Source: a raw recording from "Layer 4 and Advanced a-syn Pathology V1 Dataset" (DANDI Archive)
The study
Alpha-synuclein preformed fibrils, which seed Lewy-like aggregates, were injected into mouse primary visual cortex (V1), and neuronal calcium was imaged there in vivo: in layer 4 (Scnn1a-Cre:GCaMP8s mice, 3-6 months after injection) and at advanced pathology (Thy1-jRGECO1a mice, 11-13 months). The file does not say whether this mouse received fibrils or was a control.

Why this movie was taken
It is one of many recordings, a spontaneous activity run in a live Scnn1a-Cre:GCaMP8s mouse 4 months after injection. GCaMP8s, mainly in layer 4 excitatory neurons, brightens when they fire; it does not label aggregates. Left: two-photon fluorescence, fixed contrast. Right: same field, dF/F above each pixel's 30th percentile in the clip, black 0% to white +77%; decreases below baseline are not shown, fine speckle is noise and embossed edges are tissue motion. Imaged at 10 Hz; 4 raw frames averaged per movie frame (0.4 s), so faster events are blurred. The clip is raw frames 2061-2660 of 3000, shown as 0 to 59.6 s. Frames were rigidly aligned (largest shift 4 px), resized and smoothed; bleaching is uncorrected. Depth and scale are not recorded; orientation may be rotated or mirrored.

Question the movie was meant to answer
Which neurons in this field change calcium during the spontaneous run, when, how often, and singly or together?

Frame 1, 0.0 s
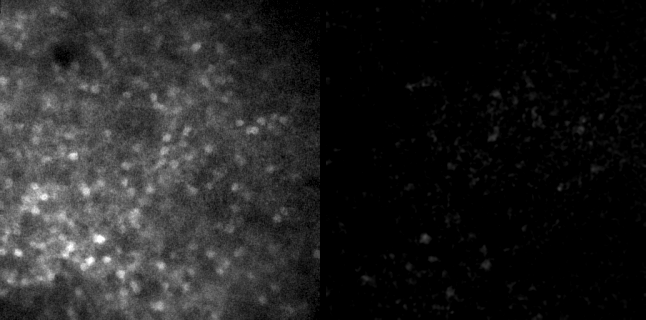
This field holds layer 4 excitatory neurons of mouse primary visual cortex, seen as densely packed small round somata in a diffuse glow of labelled dendrites and axons. These cells normally receive visual input from the thalamus, excite one another, and pass the signal mainly to layer 2/3. When one fires, calcium enters through voltage-gated channels and binds GCaMP8s, so a brightening soma reports recent spiking, not individual spikes at this time resolution. The round unlabelled gap is probably a blood vessel. In a spontaneous run, activity should reflect ongoing thalamic and cortical drive and the animal's arousal, and the question is which cells fire, how often, and whether together. Alpha-synuclein aggregates could disturb such firing, but they are not labelled here and this mouse's treatment is unknown.

At the start the population is mostly quiet. Only a few somata rise modestly above baseline, including the brightest cell in the strongly labelled cluster and several scattered neighbours; these could be weak firing or the tail of earlier transients. Many bright somata show no dF/F signal, so their brightness probably reflects indicator level, resting calcium or focus more than current firing. The fine speckle in the dimly labelled region is noise.

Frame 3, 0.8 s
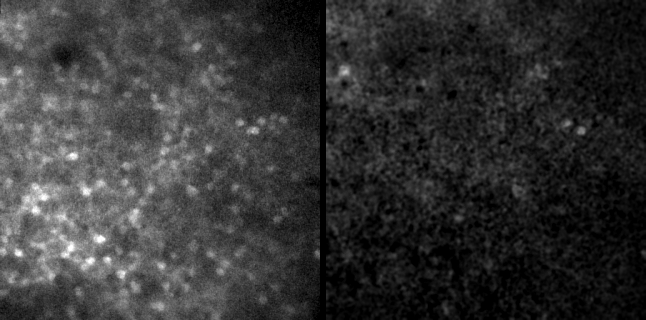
Layer 4 moves from near quiet to weak, widespread activation. A diffuse dF/F rise appears first near the vessel-side edge of the field by 0.4 s, then spreads through the upper and middle field by 0.8 s, leaving the strongly labelled cluster much less affected. Since it fills the space between somata, it probably reports calcium in many dendrites and axons receiving or carrying shared thalamic or recurrent cortical drive, perhaps with a change in arousal. A small focal shift could also contribute, as some somata stay dark within the glow.

Few somata stand out against this rise. Two neighbours in the isolated row of cells brighten together, faintly at 0.4 s and clearly at 0.8 s, suggesting shared input or coupling, though one coincidence cannot show which. A soma below the vessel also brightens by 0.8 s, but the dark spot beside it suggests some tissue motion. The brightest cluster cell has meanwhile fallen to baseline, favouring the tail of an earlier transient.

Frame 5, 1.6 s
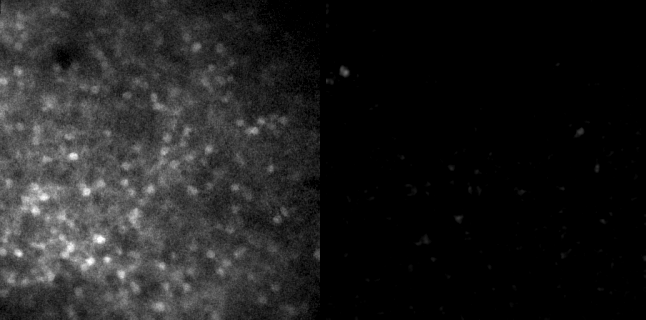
The shared activation of layer 4 ends within about a second. At 1.2 s the diffuse dF/F signal has gone from much of the field but lingers on the vessel side and in the middle, toward the strongly labelled cluster. By 1.6 s it has vanished almost everywhere, even the baseline speckle, so fluorescence between the somata is now below its usual level. Dendrites and axons probably lost their common drive together, perhaps as the network entered a quieter state. The uneven retreat might be a travelling wave, but a focal shift could also darken the whole field.

A few cells outlast this fall. The soma below the vessel is strongest at 1.2 s and still raised at 1.6 s without the dark neighbour, which favours real firing over the tissue motion suspected earlier. In the isolated pair, one cell returns to baseline while its partner stays weakly raised, so their shared onset did not bring equal activity.

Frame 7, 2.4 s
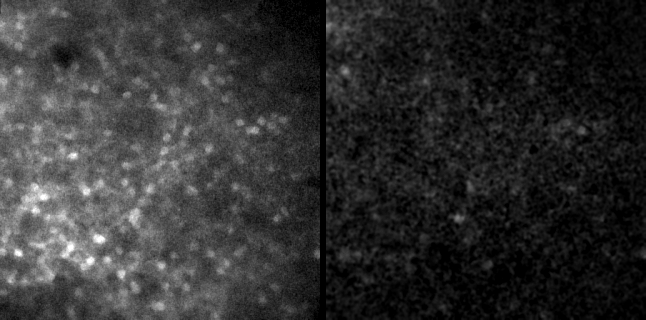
Layer 4 comes back to roughly its usual fluorescence within about 0.8 s, without a new burst. The background speckle returns first at 2.0 s, on the vessel side and toward the strongly labelled cluster, then covers most of the field by 2.4 s. Shared synaptic drive to dendrites and axons may be recovering from the same side where the earlier rise began. Somata keep their contrast, and even gain a little, as the glow around them rises, which argues against a focal shift as the main cause of the diffuse swings without excluding one.

A few cells follow their own time course. One soma beside the cluster is faint at 1.6 s, stronger at 2.0 s and still raised at 2.4 s, probably from a short run of spikes. The soma near the vessel holds a steady moderate rise, weaker than at 1.2 s, so it probably still fires a little. The isolated pair stays only weakly active. Firing here is therefore sparse and staggered, not clearly synchronous.

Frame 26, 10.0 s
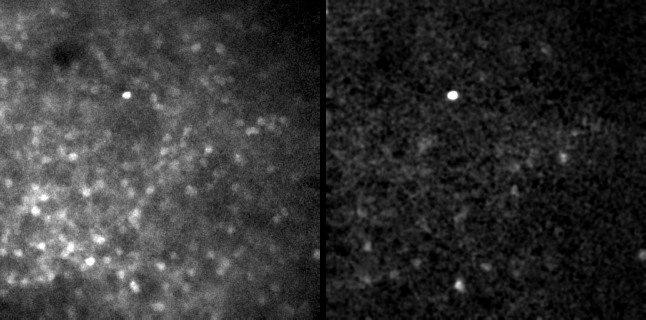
One layer 4 neuron now fires far more strongly than its neighbours. This soma, between the vessel and the middle of the field and distinct from the earlier cell below the vessel, is faintly raised at 6.4 s, climbs through 7.6 and 8.8 s, reaches the dF/F ceiling by 9.2 s and is still there at 10.0 s. Because GCaMP8s normally loses half its signal within about 0.2 s in mouse brain [PMC10060165], the climb probably reflects sustained or accelerating spiking. It continues while the surrounding diffuse signal is low, so a focal shift cannot easily explain it.

Other cells take turns. The soma beside the cluster stays active until 4.8 s and is quiet by 6.4 s. One at the field edge beside the cluster reaches the ceiling at 5.2-5.6 s and then fades, and a cluster cell peaks with it at 5.6 s, as if briefly sharing input. One of the brightest cluster cells is raised from 7.2 to 8.8 s; another cell below the cluster is strong by 9.6-10.0 s. The diffuse signal swells at 4.8 s, falls by 6.4 s and returns by 10.0 s, without recruiting most of these somata together. Firing remains sparse and largely independent, though whether the swings are synaptic or focal is unresolved.

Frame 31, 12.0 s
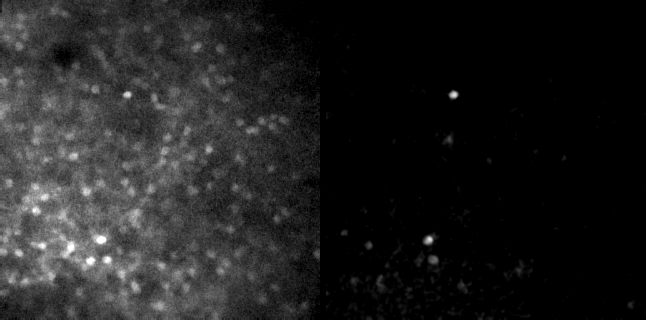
A second layer 4 neuron, at the edge of the strongly labelled cluster, switches on abruptly. It is silent at 10.4 s, bright at 10.8 s, strongest near 11.2 s and still raised at 12.0 s, as expected from a brief spike burst followed by calcium clearance or further weaker firing. Two cells just below it rise faintly at 11.2 s; one is clearer at 12.0 s, perhaps from shared local input, though this is a single episode. The earlier strong neuron slowly dims but stays well above baseline, so its firing has probably slackened rather than stopped.

The new cell's onset coincides with a diffuse rise between somata, suggesting common drive, but most somata do not join. That glow collapses by 12.0 s while active cells stay raised and many others remain distinct, which favours a real drop in neuropil calcium over simple defocus without excluding a focal shift. Elsewhere, one cluster cell peaks at 10.4 s, the cell below the cluster fades, and another nearer the vessel rises briefly at 11.6 s, so recruitment remains staggered.

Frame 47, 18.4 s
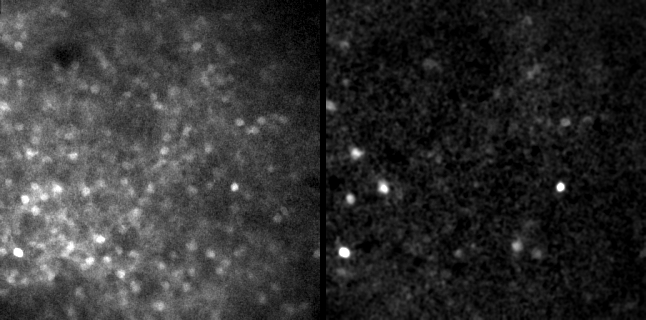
Layer 4 activity passes to a new set of neurons, and more are strongly active at once than earlier. The earlier strong cell and the cluster-edge cell fade to near baseline by 15.2-16.4 s, as expected when firing slackens and calcium clears. Two widely separated cells, one at the cluster's outer margin and one far across the field, are faint at 14.0 s, rise while the diffuse signal is low at 15.2 s, and are near the ceiling from 16.4 to 18.4 s. This favours sustained spiking over a focal shift; their matching onset suggests shared drive, but it is one episode. Short processes around the margin cell at 16.4 s are probably calcium-filled proximal dendrites.

Other cells differ: one in the cluster peaks near 17.2 s, while one above it is active at 14.0 s, weakens, then brightens again at 18.4 s, as a neighbour lights strongly. That last step accompanies a diffuse rise, so common input may help, yet most somata stay quiet.

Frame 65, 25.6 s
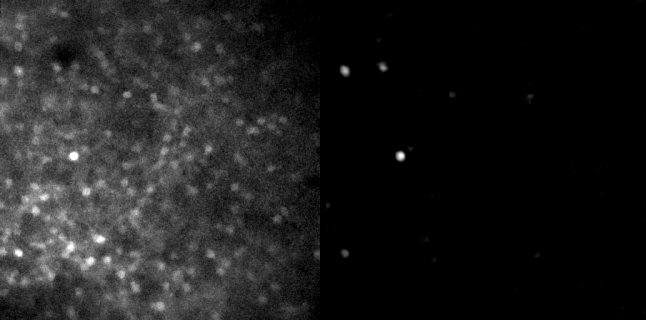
Layer 4 activity changes hands again, and cells that were strongly active together stop at different times. The far cell and one cluster cell are weak by 20.8 s, whereas the margin cell stays near the ceiling until then and declines through 24.4 s. Their earlier matching onset therefore did not impose a shared end; each cell's spiking probably depends on its own inputs and excitability.

A neuron above the cluster, silent at 20.8 s, rises at 22.0 s, weakens at 23.2 s, then reaches the ceiling at 24.0-24.4 s, suggesting two bouts of spiking. A soma touching it follows much the same course, rising at 22.0 s, dipping and strengthening again by 24.0 s, so the two probably share input; by 25.2 s this partner has dropped while the first cell stays at the ceiling. A diffuse patch nearby also appears at 22.0 s but persists while the cells dip, so it is probably neuropil or an out-of-focus cell rather than only their dendrites. A vessel-side soma climbs by 24.4 s, and another beside the vessel is clear from 25.2 s.

By 25.6 s neuropil fluorescence drops about 12% below baseline across the field, yet these three strong somata stay raised and others remain sharp. Reduced shared synaptic drive fits better than a focal shift.

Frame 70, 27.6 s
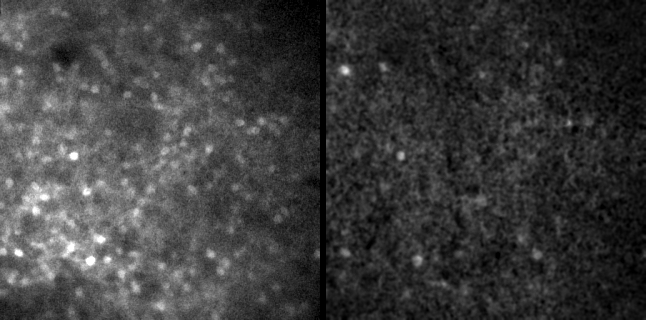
The neuropil signal recovers across layer 4 while the neuron above the cluster winds down, so the two move in opposite directions. That soma stays strongly raised until 26.4 s, then falls to a modest level by 27.2-27.6 s. GCaMP8s normally reports the end of spiking faster than this, so its firing probably tapers off. The soma beside the vessel fades earlier, by about 26.8 s, whereas the vessel-side soma remains clearly raised, so cells active together again part ways.

The background returns from 26.4 s and builds steadily to 27.6 s, fitting recovering shared synaptic drive. One strongly labelled cluster cell becomes clear during this rise, at 26.8-27.2 s, and a cell well outside the cluster stays weakly raised; few others join, so any common input brings little strong firing. Resting somata keep or slightly gain contrast as the surrounding glow rises, which does not fit a loss of focus.

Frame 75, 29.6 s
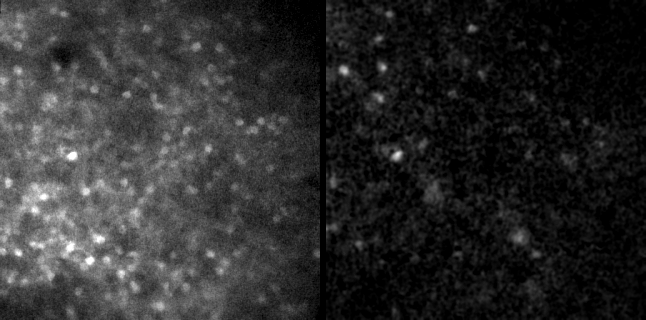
Layer 4 neurons resume strong firing in separate cells while the shared neuropil signal subsides. A neighbour touching the neuron above the cluster lights at 28.0 s as that neuron brightens slightly, and both fade together by 28.8 s, which suggests brief common input. At 29.2 s only the original neuron jumps to near the ceiling and stays there at 29.6 s, so its wind-down was not final. Its slightly shifted, elongated outline leaves an overlapping cell or small movement possible.

The vessel-side soma stays active throughout, while the one beside the vessel rises again from 28.4 s and another below it joins at 29.2 s. A few more appear near that edge, suggesting locally shared drive. The cluster cell is already weak by 28.0 s.

Neuropil falls by 28.4 s, partly rebounds at 28.8 s, mainly away from the cluster, then drops again. Strong somatic firing therefore does not follow it. Two blurred patches outlast the fall and are probably out-of-focus cells or local dendrites.

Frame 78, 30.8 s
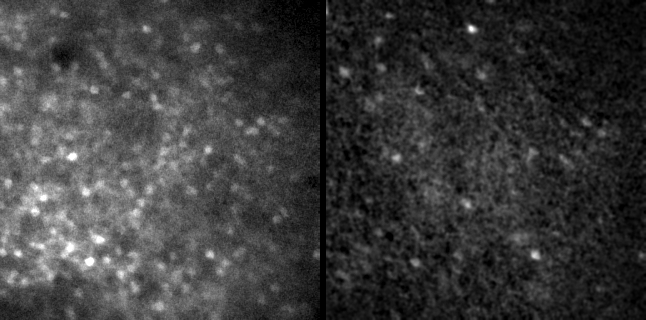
Strong firing in layer 4 passes from the neuron above the cluster to scattered cells elsewhere. That neuron stays high at 30.0 s, then steps down to a modest level by 30.8 s, so this bout is probably tapering off; the vessel-side soma has already weakened by 30.0 s. A distant cell near the field's edge, on the far side from the cluster, climbs from weak to strong by 30.4 s and holds there. One soma near the vessel and one in the cluster switch on together at 30.0 s, but the first fades at once while the second strengthens at 30.4 s and then weakens.

Neuropil partly recovers at 30.0 s and swells by 30.8 s, when a mid-field soma lights and another beyond the cluster strengthens. Shared drive may help, but streaks and a dark spot at that moment indicate tissue motion, so these last rises are less certain. The two blurred patches fade as neuropil rises, which supports local sources rather than field-wide drive.

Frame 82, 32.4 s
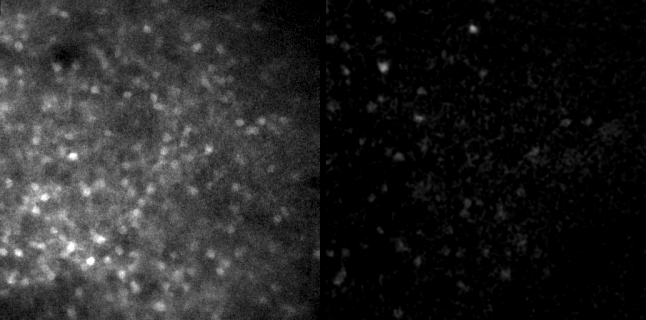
Layer 4 firing thins out, then a few vessel-side neurons take over just before the shared neuropil signal collapses. The distant cell near the field's edge stays strong through 32.0 s and is weaker by 32.4 s, so its bout probably lasted about two seconds before slackening. The mid-field soma is almost gone by 31.2 s, along with the motion streaks, so its rise was a very brief burst or largely tissue motion. The cell beyond the cluster instead fades over several frames, more like real calcium clearing.

At 32.0 s a soma touching the vessel and another between the vessel and mid-field brighten together, perhaps through shared input. By 32.4 s the first remains clear while the second weakens.

Neuropil dips at 31.2 s, partly recovers, first toward the vessel side, then drops below baseline almost everywhere at 32.4 s. Many somata stay faintly raised then; reduced synaptic drive fits, but so does a focal shift that favours somata over neuropil.

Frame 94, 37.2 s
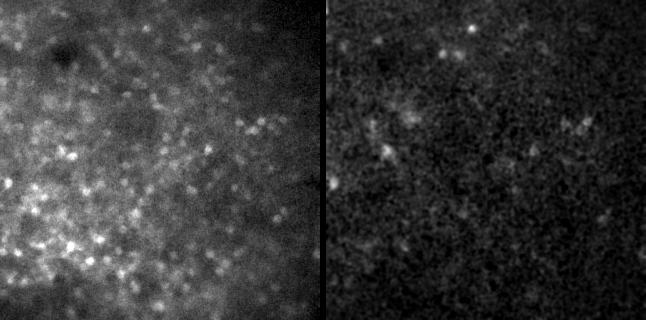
Layer 4 passes through its deepest quiet spell since about 26 s, then regains activity through a few local groups. By 33.2 s neuropil is about 11% below baseline and most somata are too, leaving only a few such as the distant edge cell and, faintly, the vessel-touching cell. Since most somata fall too, the focal shift favouring somata suggested at 32.4 s is less likely; withdrawn network drive fits better, though axial motion remains possible.

At 33.6 s neuropil rebounds across the whole field within one frame, then slips back by 34.0 s. With that brief rebound a soma above the cluster switches on: it is the neighbour that lit at 28.0 s, not the earlier strong neuron, which stays weak beside it. This neighbour stays raised to 37.2 s, probably through renewed spiking triggered by shared input. A mid-field cell rises at 33.6-34.0 s but soon weakens. The distant edge cell weakens, then fires strongly again from 36.4 s.

Neuropil returns by 35.6 s, dips, and swells again by 37.2 s. The isolated row is raised from 35.6 s; by 37.2 s a pair near the distant cell and one soma at the field margin are also clear. A blurred patch near the vessel side swells with neuropil, probably local dendrites or out-of-focus cells.

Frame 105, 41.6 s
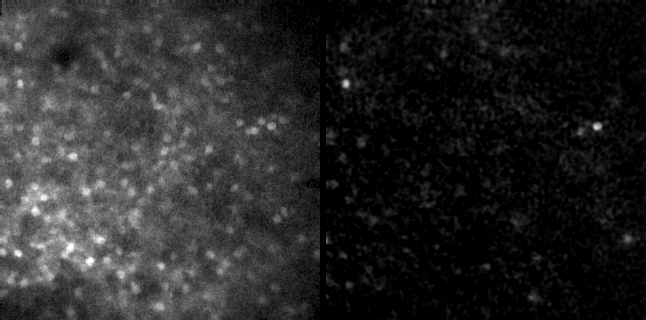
Layer 4 firing passes from the neighbour above the cluster to cells elsewhere, and two of these keep firing as neuropil calcium falls away. That neighbour and the field-margin soma reach their peaks together at 37.6 s, as neuropil swells, and have lost about half their signal by 38.4-38.8 s, while the distant edge cell fades sooner. Shared input may have driven them all. A soma beyond the cluster lights abruptly at 38.0 s and declines unevenly over about three seconds, probably from a burst with weaker later firing.

A soma near the vessel is clear by 38.4 s, strongest at 40.0-40.8 s and still high at 41.6 s, suggesting sustained spiking. In the isolated row, a different member from the one leading at 37.2 s brightens by 39.2 s; neighbours join at 40.0-40.8 s, but it alone stays strong. Shared input may recruit the row, with each cell ending its bout separately.

A cell at the cluster margin with short processes, probably proximal dendrites, is raised from 38.4 to 40.4 s. Tissue motion, strongest at 39.6-40.0 s, makes fainter rises then unreliable. By 41.6 s neuropil has fallen back to baseline, fitting reduced network drive.

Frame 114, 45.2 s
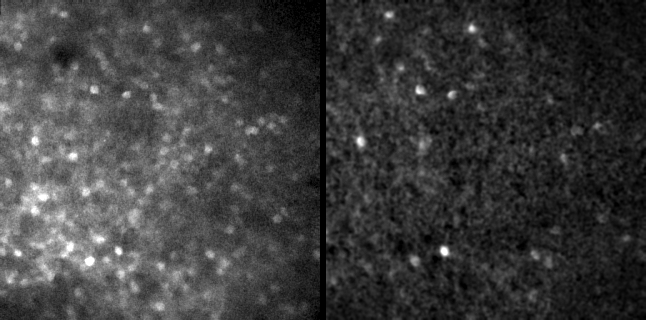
Layer 4 drops into another quiet spell, shallower than the one at 33.2 s, then several neurons fire together as network drive returns. At 42.4-42.8 s neuropil is about 6% below baseline and most somata fall too, probably from withdrawn synaptic input, though axial motion remains possible. The near-vessel cell fades through this trough and is weak by 44.0 s. The leading row member lasts a little longer, so their bouts again end separately.

Two neurons start before the neuropil recovers. The distant edge cell, already active in two earlier bouts, is visible again by 42.4 s and climbs from 43.2 s. Another, beside the bright cluster cells, is faint at 42.8 s and climbs to the ceiling by 44.8 s, suggesting sustained or accelerating spiking.

Neuropil returns by 44.0 s. Two somata below the vessel and one between vessel and cluster are then clear at 44.8 s and stronger at 45.2 s. One of the pair below the vessel is the neuron that fired so strongly at 10.0 s, now in a new bout. This sequence suggests shared input pushing selected cells past threshold, since most still do not join. A blurred patch rising with them is probably local dendrites or an out-of-focus cell.

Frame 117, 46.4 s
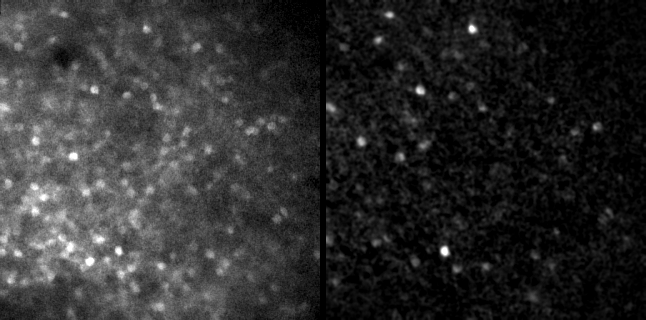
Several layer 4 neurons keep firing as shared neuropil drive eases. Neuropil calcium is high at 45.2-45.6 s and subsides toward baseline by 46.4 s, without dropping below it. The neuron beside the bright cluster cells stays near the ceiling, and the distant edge cell strengthens, so their spiking is probably sustained by their own inputs and excitability.

The two somata below the vessel, clear together at 45.2 s, now diverge: one stays strong while its partner, the neuron prominent at 10.0 s, falls to about half by 46.4 s. Two members of the isolated row rise at 45.6 s, but one outlasts the other. A soma in mid-field flashes at 45.6 s and is faint by 46.0 s, probably after a very short burst.

Other cells come up as neuropil falls. The neuron above the cluster, quiet for more than ten seconds, is clear again by 46.0 s, and another beside the vessel is clearer by 46.4 s. The blurred patch narrows but survives, which favours a local cell or dendrites. Resting somata keep their contrast as the neuropil falls, so defocus is unlikely.

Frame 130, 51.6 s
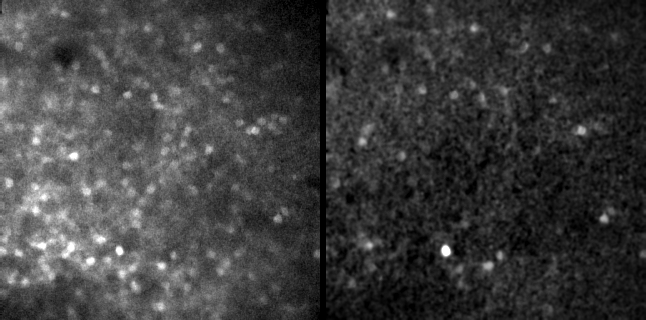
One layer 4 neuron keeps firing while activity around it changes hands. The cell beside the bright cluster cells stays strongly raised throughout, dimming somewhat around 48.0-49.2 s and regaining the ceiling by 50.4-51.6 s. This persistence through neuropil swings, far longer than GCaMP8s decay, suggests repeated or sustained spiking that depends on its own inputs and excitability.

The distant edge cell and another active soma on the far side of the vessel, near the field margin, stay strong through 48.0 s, then weaken by 50.0 s. In a touching pair between vessel and cluster, the upper member lights abruptly at 47.6 s as the lower cell is already fading, so the partners peak in turn. A soma touching the vessel follows at 48.0 s, while neuropil is falling back to baseline from its swell at 47.2 s.

A soma to the far side of the persistent cell flashes at 50.8 s and weakens by 51.6 s, when its neighbour becomes clear; motion streaks make fainter rises at 50.8 s doubtful. Neuropil then swells, and one member of the isolated row brightens, perhaps through shared drive, but recruitment stays selective.

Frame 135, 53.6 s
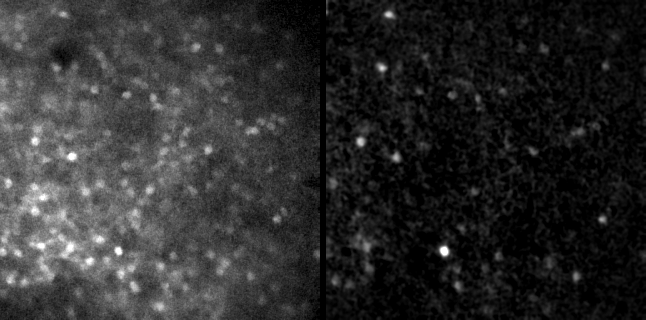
A vessel-side group of layer 4 neurons switches on almost together as shared neuropil drive recedes. Neuropil calcium declines gradually from its swell at 51.6 s and is near, but still slightly above, baseline by 53.6 s. At 52.4 s the soma touching the vessel jumps from faint to strong and the neuron above the cluster, or a cell overlapping it, becomes strong; the margin cell beyond the vessel follows at 52.8 s. These near-matching onsets suggest brief common input to selected cells. Their later courses differ: the vessel-touching and margin cells remain clear at 53.6 s, probably from continued spiking, while the cell above the cluster peaks by 52.8 s and dims.

In the touching pair, the lower cell now strengthens while its partner fades, reversing their order around 48.0 s, so neither consistently leads. The isolated-row member, strongest near 52.0 s, declines with neuropil. A distant soma on the cluster's far side flashes at 52.8 s and is weaker by 53.6 s, as after a short burst. The persistent cell stays near the ceiling through these swings.

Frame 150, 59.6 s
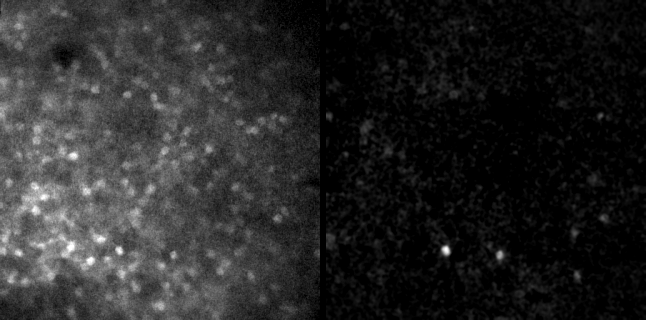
Layer 4 falls into the deepest quiet spell of the clip, then activity returns in a few cells, mostly on the cluster's far side. The vessel-side group fades from 54.0 s, and by 55.6-56.0 s neuropil is about 14-17% below baseline and almost all somata are too. The somata still look sharp, so withdrawn synaptic drive fits better than simple defocus, though axial motion remains possible. The persistent cell does not escape this trough: its signal falls from near the ceiling to about a third of that by 56.0 s, more than the surrounding dimming explains, and is high again by 56.8 s. It too probably depends partly on shared drive.

As neuropil recovers at 56.8 s, the distant far-side soma that flashed at 52.8 s brightens strongly again, with two close neighbours weaker. It fades by 58.4 s, while a soma nearer the persistent cell climbs to near the ceiling, then weakens by 59.6 s. Away from this side, the neighbour above the cluster rises briefly at 57.6-58.0 s. The persistent cell dips at 57.6 s and rebounds at 58.4 s, suggesting repeated spiking bouts rather than fixed high calcium. A shallower dip in neuropil follows at 58.8-59.2 s.

Over the clip, firing stays sparse: small groups sometimes start close together, and some stop together while others part ways. With treatment unknown, none of this can be attributed to alpha-synuclein.

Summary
Layer 4 excitatory neurons normally combine thalamic input with excitation from one another, and GCaMP8s reports the calcium that enters when they spike. Over this minute, activity passed between small sets of neurons while most somata stayed quiet. Weak diffuse activation at 0.8 s was gone by 1.6 s. One cell near mid-field climbed to the ceiling by 9.2 s and fired again from about 44.4 s; a cluster-edge cell fired at 10.8 s, and two distant cells rose together from about 14 s but faded separately. The neuron above the cluster fired in repeated bouts (22-31 s, then briefly from 46 s and at 52.4 s, unless an overlapping cell contributed), while its touching neighbour was active at 33.6-39 s. A distant edge cell had three bouts, from 29.6, 36.4 and 43 s. A cell beside the bright cluster cells rose from 42.8 s and stayed active, with dips, to 59.6 s. A vessel-side group started within 0.4 s at 52.4-52.8 s.

Neuropil calcium swelled and fell throughout, by up to about 15% above and 17% below baseline, with the deepest troughs near 12.5, 26, 33 and 56 s. Some strong somata outlasted these falls or began before recovery, but most cells dimmed too. Selected cells probably respond to shared drive according to their own inputs and excitability. Somata stayed sharp through the troughs, so axial motion is unlikely to be the main cause, except around 38.8-40.0 s, when real tissue motion occurred.

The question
Partly answered. Just under a hundred somata showed a clear rise at least once. About half of them had one detectable bout and most others two or three, though these counts depend on threshold. The clearest are the mid-field and cluster-edge cells at 10-12 s, the cell above the cluster and vessel-side cells at 24-30 s, several scattered cells at 45.2 s, and the persistent cell with a far-side cell at the end. Activity was mostly staggered, with occasional shared onsets (14.0, 45.2, 52.4 s). Onsets clustered beyond chance in one analysis of the somata and not in another; offsets clustered in both. Exact rates, weak events and true synchrony remain unresolved because fast events are blurred, neuropil contaminates somata and motion is present.

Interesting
First, one neuron stayed raised for about 17 s (42.8-59.6 s), although GCaMP8s normally loses half its signal in about 0.2 s [PMC10060165]. It dropped to about a third of its level in the trough at 56.0 s and was high again within a second, which favours repeated spiking over slow calcium clearance. I am confident of the persistence, not its cause. Unaveraged traces and targeted electrical recording would test this, and comparing fibril-injected with control mice would test any link to pathology.

Second, the deep troughs came at irregular intervals, from about 3 to 13 s, with no sign of a rhythm. They could reflect arousal or withdrawn synaptic drive. Neuropil signals elsewhere in mouse V1 are coherent over at least 200 micrometres and depend on brain state [PMC5519560]. Blood absorbing light is less likely to explain everything: the steepest changes take under a second, and calcium-independent GFP in V1 layer 2/3 changed by only about 1% on average at locomotion onset [PMC12119086]. Similar swings appear in a second recording from this mouse. Confidence in any one cause is low. Pupil, locomotion and vessel diameter, plus a calcium-independent red marker, would distinguish them.

Third, single examples show cells starting together and stopping apart, but across the population endings cluster in time at least as much as beginnings. Shared withdrawal of drive may therefore end firing in many cells, with a few continuing on their own inputs. Leftover neuropil contamination could also produce this, so confidence is low. Better neuropil correction and the full run, tested against time-shifted traces, would settle it.

